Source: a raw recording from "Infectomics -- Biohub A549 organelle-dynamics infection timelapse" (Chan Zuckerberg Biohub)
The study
A collection of live A549 human lung adenocarcinoma cells carrying fluorescent organelle reporters, filmed over time on Mantis, a combined label-free and light-sheet microscope, either uninfected or given Zika or dengue virus.

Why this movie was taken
It is one of nine fields from well B4, where dengue virus was added at MOI 5; nine uninfected fields (well C3) are the control for this marker pair. Fields were collected systematically, not chosen for an event, and fields of one well may overlap. Top panel: fluorescence, green = H2B (nucleus), magenta = CAAX (plasma membrane). Bottom panel: label-free phase of the same field, one plane. No channel shows which cells are infected. 44 frames, 27.9 min apart, from 4.5 to 24.5 h after infection (taking the archive's 'hours post perturbation' as the first frame); 0.201 µm per pixel. Fluorescence is a projection that may not span the cells' whole depth, shown at fixed contrast with gamma 0.7; the brightest parts can saturate. Bleaching, drift and focus are not corrected, so a change in brightness or sharpness need not be biological.

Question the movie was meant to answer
Do the nuclei, plasma membranes, shape, division or survival of cells in a dengue-exposed culture change over this period, and if so when, compared with uninfected fields?

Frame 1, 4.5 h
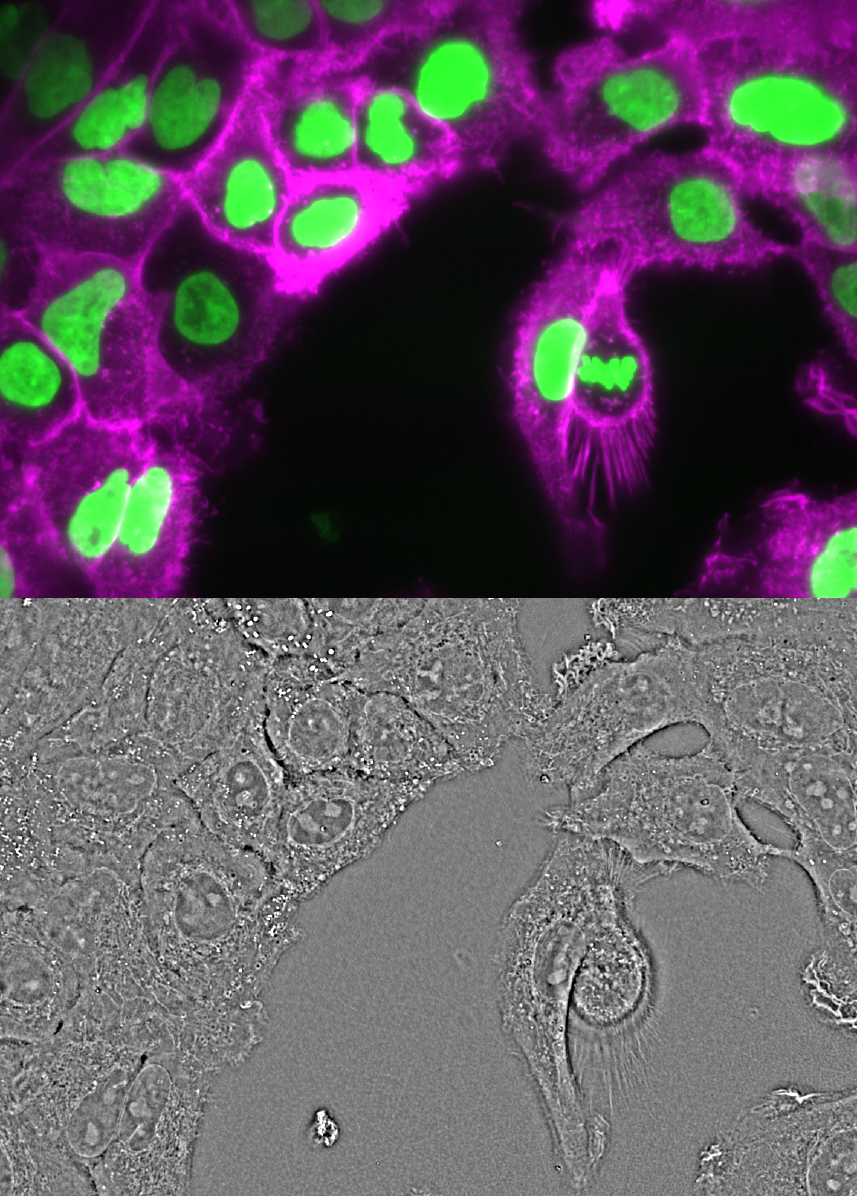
These are A549 cells, a lung adenocarcinoma line that spreads as a loose epithelial sheet, crawls into open space and keeps dividing. H2B, a core histone, reports chromatin. The prenylated CAAX tag inserts into the inner face of the plasma membrane and outlines borders, protrusions and some internal membrane. Dengue virus is known to enter by endocytosis and to replicate its RNA on remodelled ER in the cytoplasm, so neither marker sees the virus. The experiment instead asks whether infection alters nuclei, membranes, division or survival. At MOI 5 most cells probably met virus, but none can be called infected here.

At 4.5 h, early in the replication cycle, the culture looks largely healthy. Flat cells share membrane borders around a cell-free gap, and their nuclei have smooth chromatin and distinct nucleoli in phase. Lobed nuclei and uneven reporter levels probably reflect a variable tumour line rather than infection. One cell at the gap is in mitosis: it has rounded up, its chromosomes are aligned in a metaphase-like plate, and retraction fibres still tie it to the substrate. Two nuclei pressed together across the gap may be recent daughters or a binucleate cell. Crumpled, CAAX-rich folds at free cell edges are probably ruffles, which uninfected cells also make. A refractile clump with faint H2B signal, loose in the gap, is more likely debris of a dead cell, which need not be due to virus.

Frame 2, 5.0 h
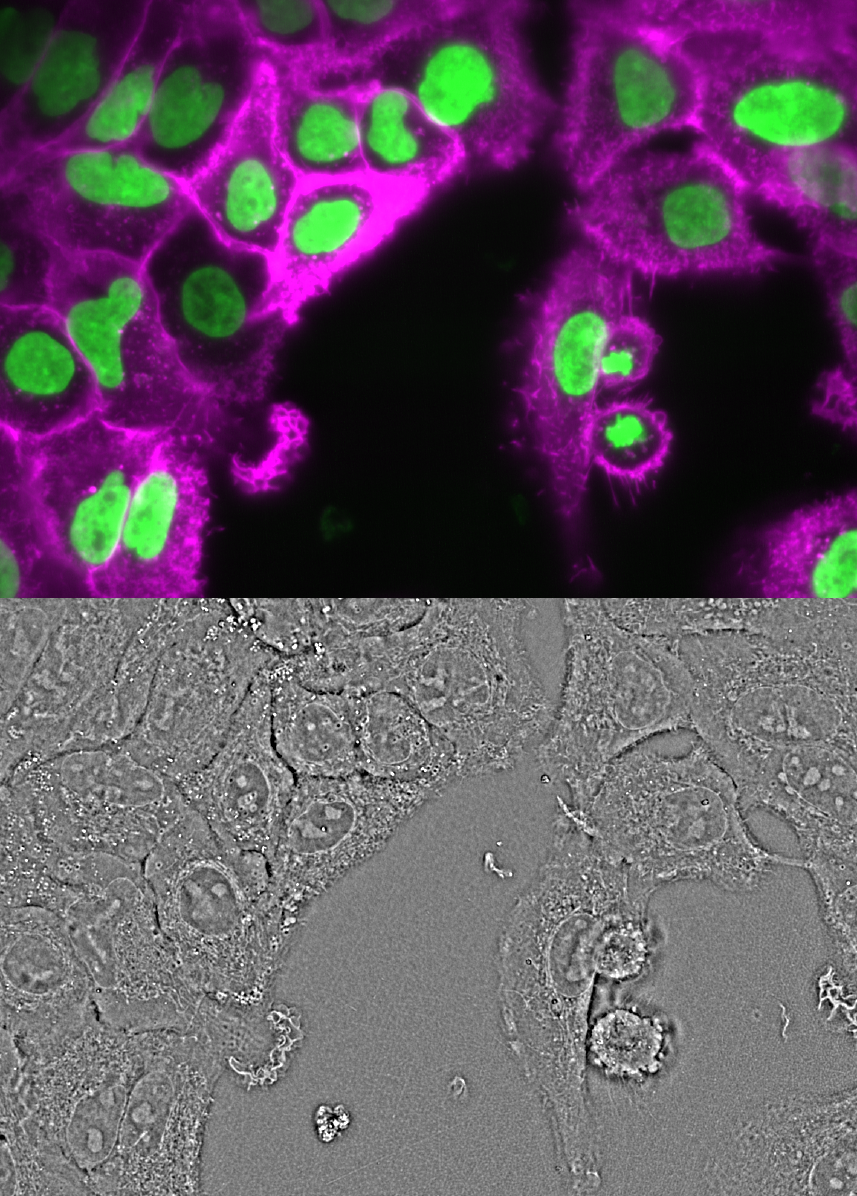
The metaphase cell has completed anaphase and cytokinesis within one 28-min interval, so the spindle checkpoint was satisfied and the division machinery worked at 5 h in the dengue-exposed culture. Its plate has become two compact, still-condensed H2B masses, each inside its own CAAX-lined cell. The daughters lie perpendicular to the former plate, along the line of the retraction fibres, which in other cultured cells help orient the spindle. Both are still rounded and have not respread. The upper one looks smaller, perhaps because it is partly tucked against its neighbour.

At the left margin of the gap, a cell has thrown up a curled, honeycombed CAAX-rich fold at the tip of a smooth, thin lamella, probably an actin-driven ruffle. The isolated clump with faint H2B signal stays free in the gap, as expected of debris. Other interphase nuclei stay intact, with no clear sign of injury.

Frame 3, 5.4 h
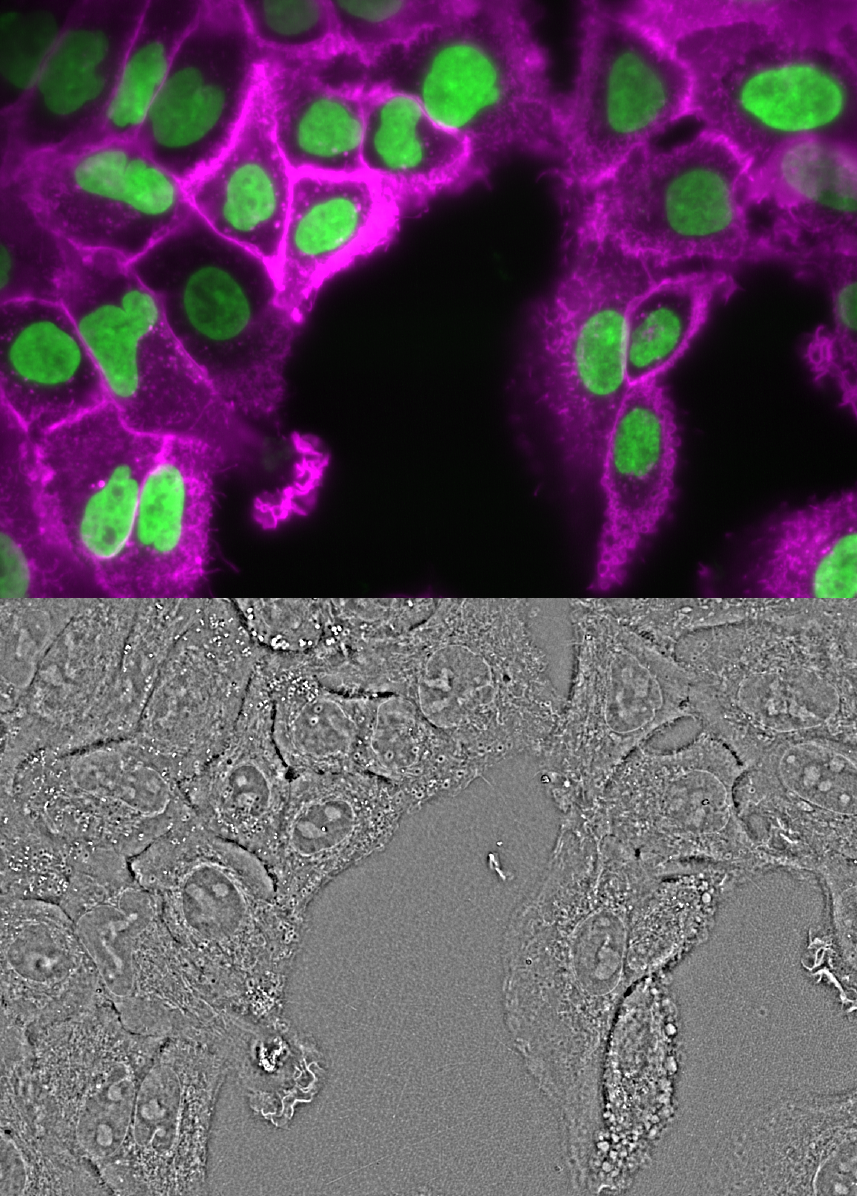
The two daughters have left mitosis. Their H2B masses have expanded into smooth oval nuclei, so the chromatin has decondensed, and nuclear envelopes have probably reformed, within about 28 min. Both cells have also flattened and elongated. The upper one wedges between its neighbours with a sharp CAAX border, while the lower stretches into the gap, its margin still granular and ringed with small CAAX loops that are probably blebs or ruffles. Lost mitotic cortical tension and rebuilt adhesions would explain this fast respreading. Their nuclei are now similar in size, so the upper daughter probably only looked smaller because it was partly hidden.

Across the gap, the ruffling cell has pushed its folded margin forward, and the refractile clump with faint H2B signal now lies just behind it, no longer free in the gap. The lamella probably caught this debris and carried it rearward, as actin flow does in other crawling cells, though chance drift is possible. Engulfment is not shown.

Other nuclei remain intact, with no visible cytopathic change.

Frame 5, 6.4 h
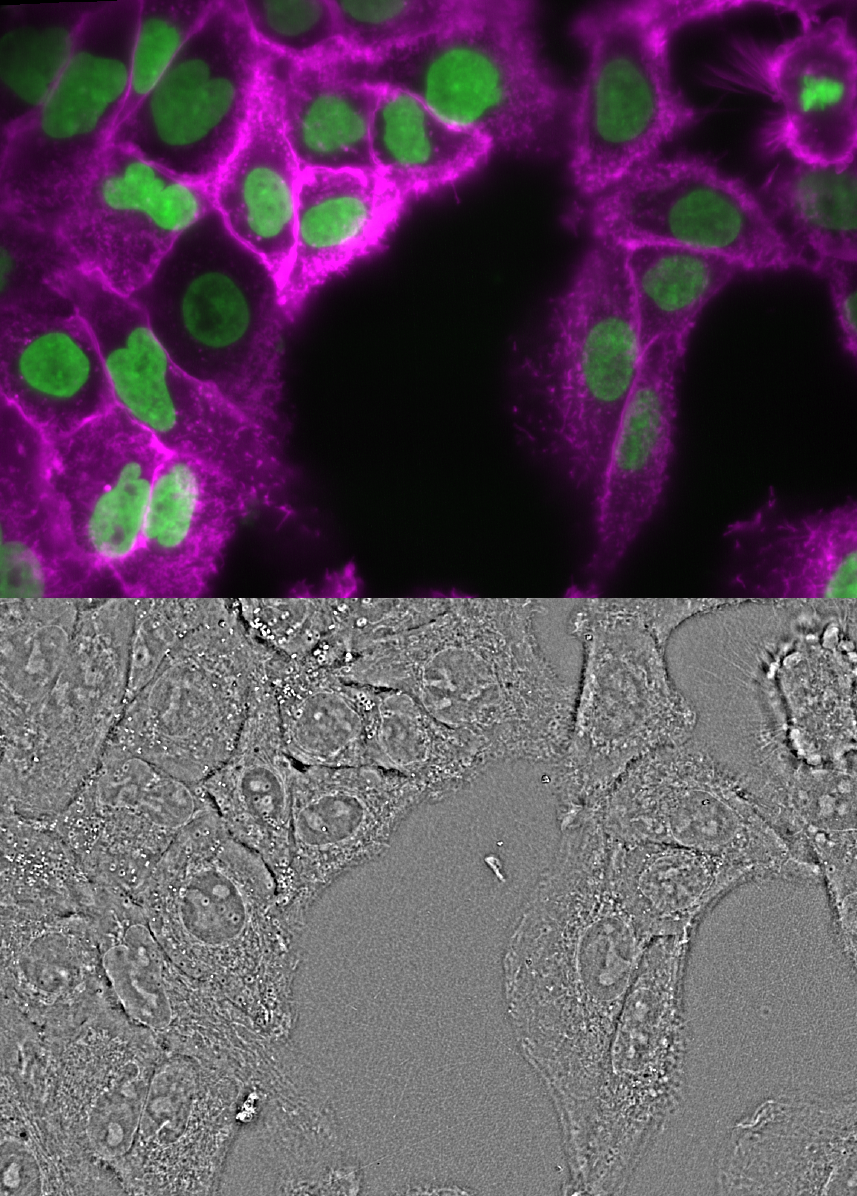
A second cell, at the upper right, has entered mitosis, so division continues in this culture past 6 h. Its large, bright, flat interphase nucleus, probably already in late G2 or early prophase, condensed within one interval into an irregular H2B ring typical of prometaphase. By 6.4 h the chromosomes have gathered into a compact, plate-like mass, though alignment looks incomplete. Its body contracted in step, first drawing out a fan of retraction fibres, then rounding up with a lumpy CAAX-rich surface. This pulled it away from its neighbour and opened new cell-free space, as expected when focal adhesions disassemble while cortical tension rises.

The earlier daughters have flattened fully, and the lower one has lost its coarse granular surface. Their H2B falls to a little under half its 5.4 h level, but adjacent interphase nuclei lose almost as much, so bleaching explains most of the dimming and chromatin spreading need not be invoked.

Across the gap, the folded margin has flattened into a thin lamella by 5.9 h, which supports the ruffle interpretation. The debris clump persists and by 6.4 h sits at the free edge of the right-hand paired-nuclei cell. No interphase nucleus looks injured.

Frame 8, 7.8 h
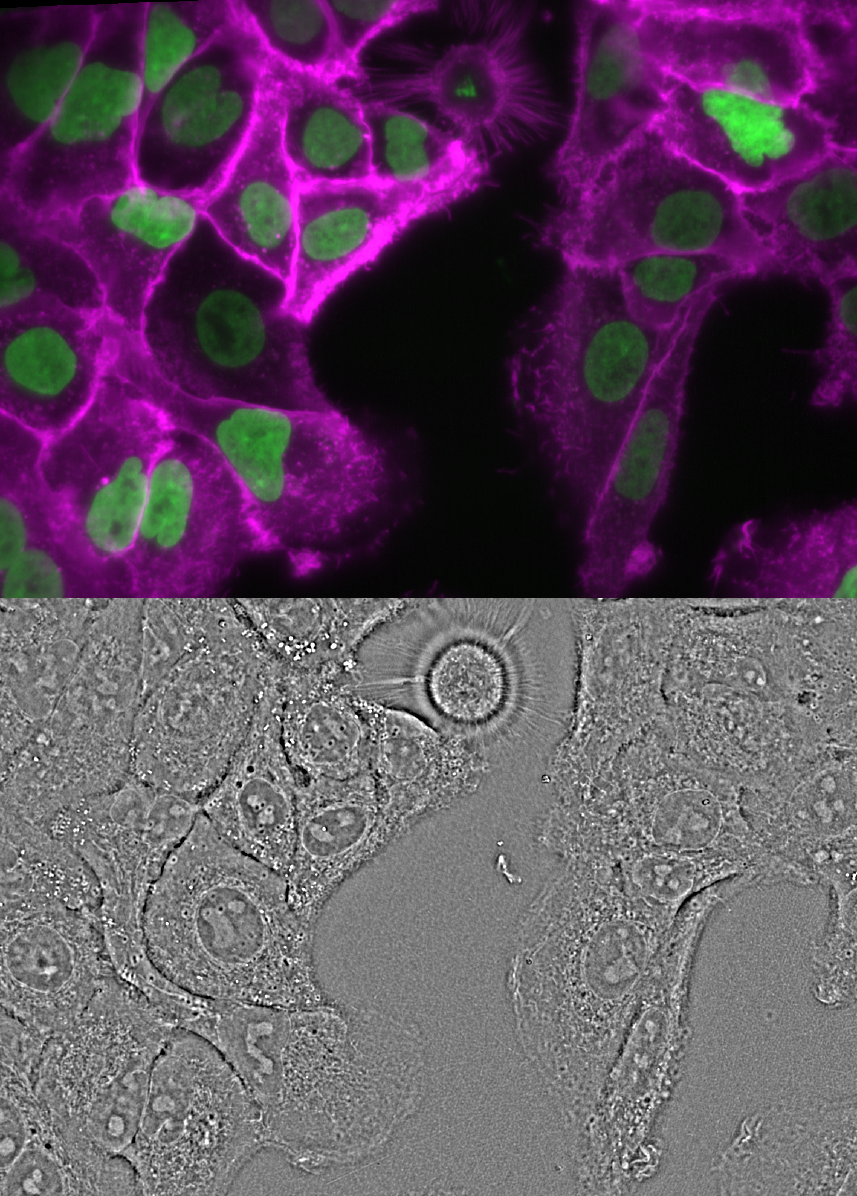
The culture keeps cycling. The upper-right mitotic cell has divided by 6.8 h, and a CAAX-rich septum lies between two H2B masses, so a furrow did form. The masses look unequal: one stays large, bright and lobed through 7.8 h, while the other is small and several-fold dimmer. This could be missegregation, but a daughter lying outside the projection depth would look similar.

A third cell, at the top of the gap, condensed its chromatin into threads by 7.3 h while still flat, then rounded into a smooth sphere held by radial retraction fibres by 7.8 h. Its H2B has shrunk to a few faint specks, probably because rounding lifted the chromosomes out of the imaged depth. Death is less likely, though the next frames must decide.

Across the gap, the right-hand paired-nuclei cell appears to take up the debris clump. The clump moves from its free edge at 6.4 h, through a CAAX-rich patch at 6.8 h, to a granular cluster beside the nucleus at 7.3–7.8 h. This resembles engulfment and inward transport, though carriage on the upper surface would look the same. CAAX clearly separates the paired nuclei, arguing against a binucleate cell. The cell with the notched nucleus has crawled into open space behind a broad lamella with transient CAAX-rich folds, consistent with ruffles. No clear cytopathic change appears.

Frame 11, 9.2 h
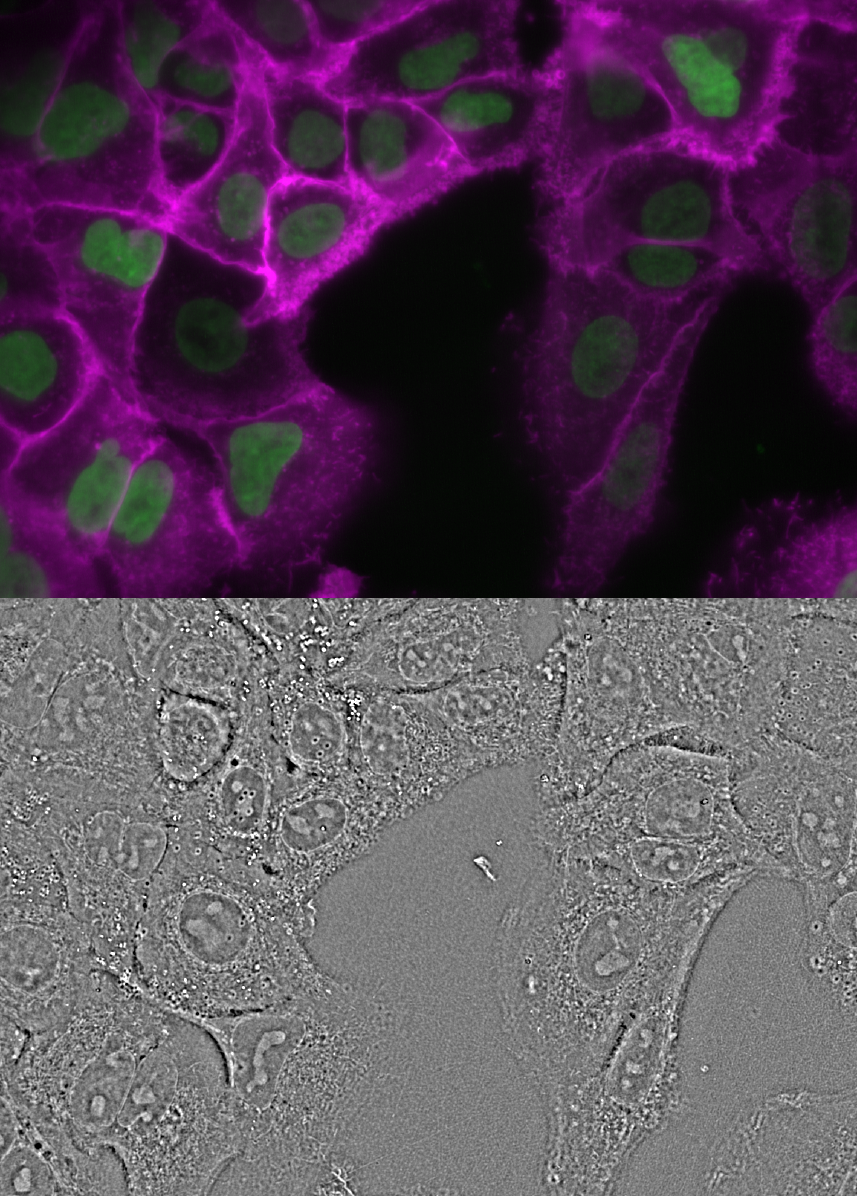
Division continues in this dengue-exposed culture, and the rounded cell at the top of the gap was indeed in mitosis, not dying. By 8.2 h it had become two already flattened daughters with separate nuclei. As they respread they bridge the gap's upper end, and by 9.2 h CAAX-lined margins of the two sides meet there, so respreading after division, as well as crawling, helps close open space.

A fourth cell, in the sheet to the upper left, has followed the same course. Its H2B became mottled at 8.2 h, it rounded up with only faint specks visible at 8.7 h, and two smaller cells occupy its place by 9.2 h, one still compact. That H2B returns after rounding both times strengthens the idea that the chromosomes rise out of the imaged depth.

The upper-right division seems to be coming undone. The CAAX septum between its unequal H2B masses is still visible at 8.2 h, but by 8.7–9.2 h I cannot trace it, and both masses lie inside one CAAX outline. The furrow may have regressed to leave a binucleate cell, although one daughter lying over the other could hide the border. Both reporters dim across the field at about the rate seen in uninfected fields, so bleaching is the likely reason. No clear cytopathic change appears.

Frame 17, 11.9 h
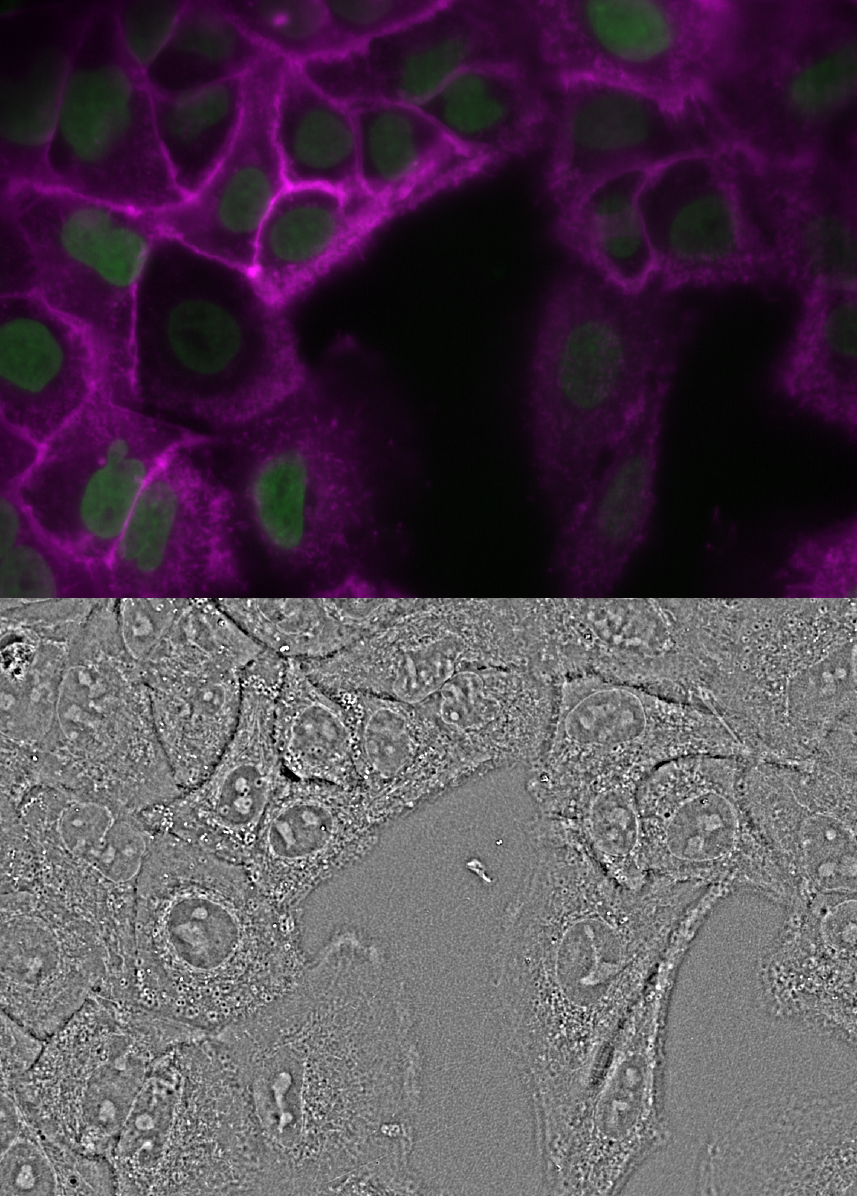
The culture has moved from dividing to spreading and rearranging, and I see no new mitosis between 9.2 and 11.9 h. In so few cells, this does not show a virus-induced arrest. The compact daughter in the upper-left sheet loses its bright phase rim and flattens by 10.1 h, completing that division. The notched-nucleus cell advances its lamella and fills the corner beside its neighbour, while its nucleus narrows from a triangle to a bean, probably squeezed by cytoskeletal forces as the cell stretches.

Beyond the gap, two stacked cells swing side by side. The smaller, the upper daughter of the 5.0 h division, contracts behind a curved CAAX border and its H2B looks uneven, but its nucleus stays intact. The upper-right pair still travels together: the small, dim nucleus stays against the bright oval one until at least 11.0 h, with a curved boundary between them in phase and one shared CAAX outline, which fits a binucleate cell left by failed cytokinesis.

CAAX-rich clumps without obvious H2B appear briefly at different places. The one that looks isolated at 11.5 h lies within the faint margin of the notched-nucleus cell's very thin lamella and is gone from that spot by 11.9 h, so it is more likely a short-lived ruffle than drifting debris.

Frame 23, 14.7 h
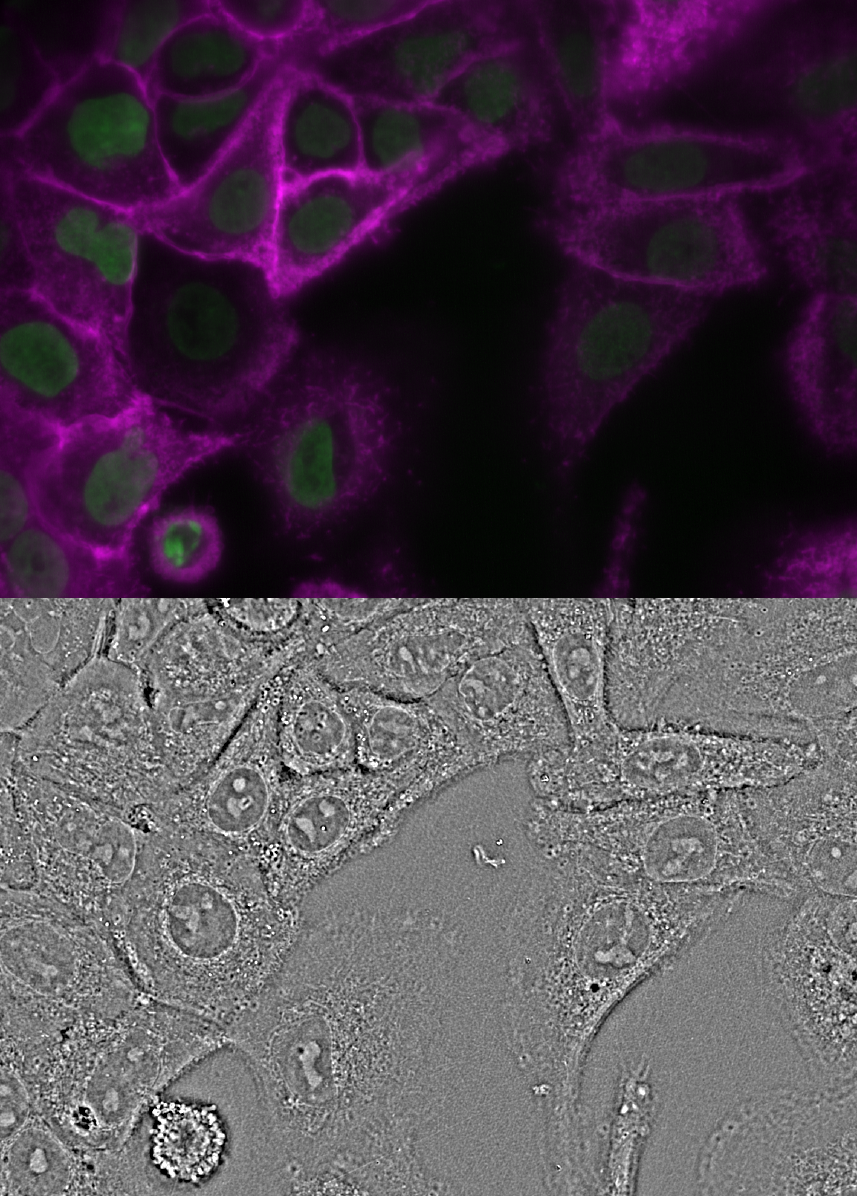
The culture now shows its first clear death-like event. The right-hand cell of the paired-nuclei pair was still flat at 13.3 h. By 13.8 h it had contracted and covered itself in refractile blebs, its nucleus pushed to one side. It then kept shrinking, and its H2B collapsed into a small mass with bright, uneven clumps by 14.7 h. The mitotic cells formed threads or plates without such dense blebbing, so this looks like apoptosis, in which caspase-driven actomyosin contraction probably causes the blebbing. A failing mitosis is less likely. The adjoining cell keeps its intact, budded nucleus, which suggests a single-cell event, and dengue is a possible cause the frames cannot establish.

The daughters of the 5.0 h division both migrate away. The slender lower one separates from its neighbour and stretches; its trailing end detaches by 14.3 h and its nucleus leaves the field, with only a thin process still in view. The small upper one slips past the neighbour stacked against it and by 14.3 h has wedged itself, elongated and with an intact nucleus, between the two sheets at the gap's upper end.

In the upper-left sheet, one large nucleus gradually brightens, from about 1.4 times the typical nucleus at 12.4 h to about twice at 14.7 h. Its area changes little and its nucleoli persist in phase, which argues against prophase. Rising H2B content or a shift in focus could explain it.

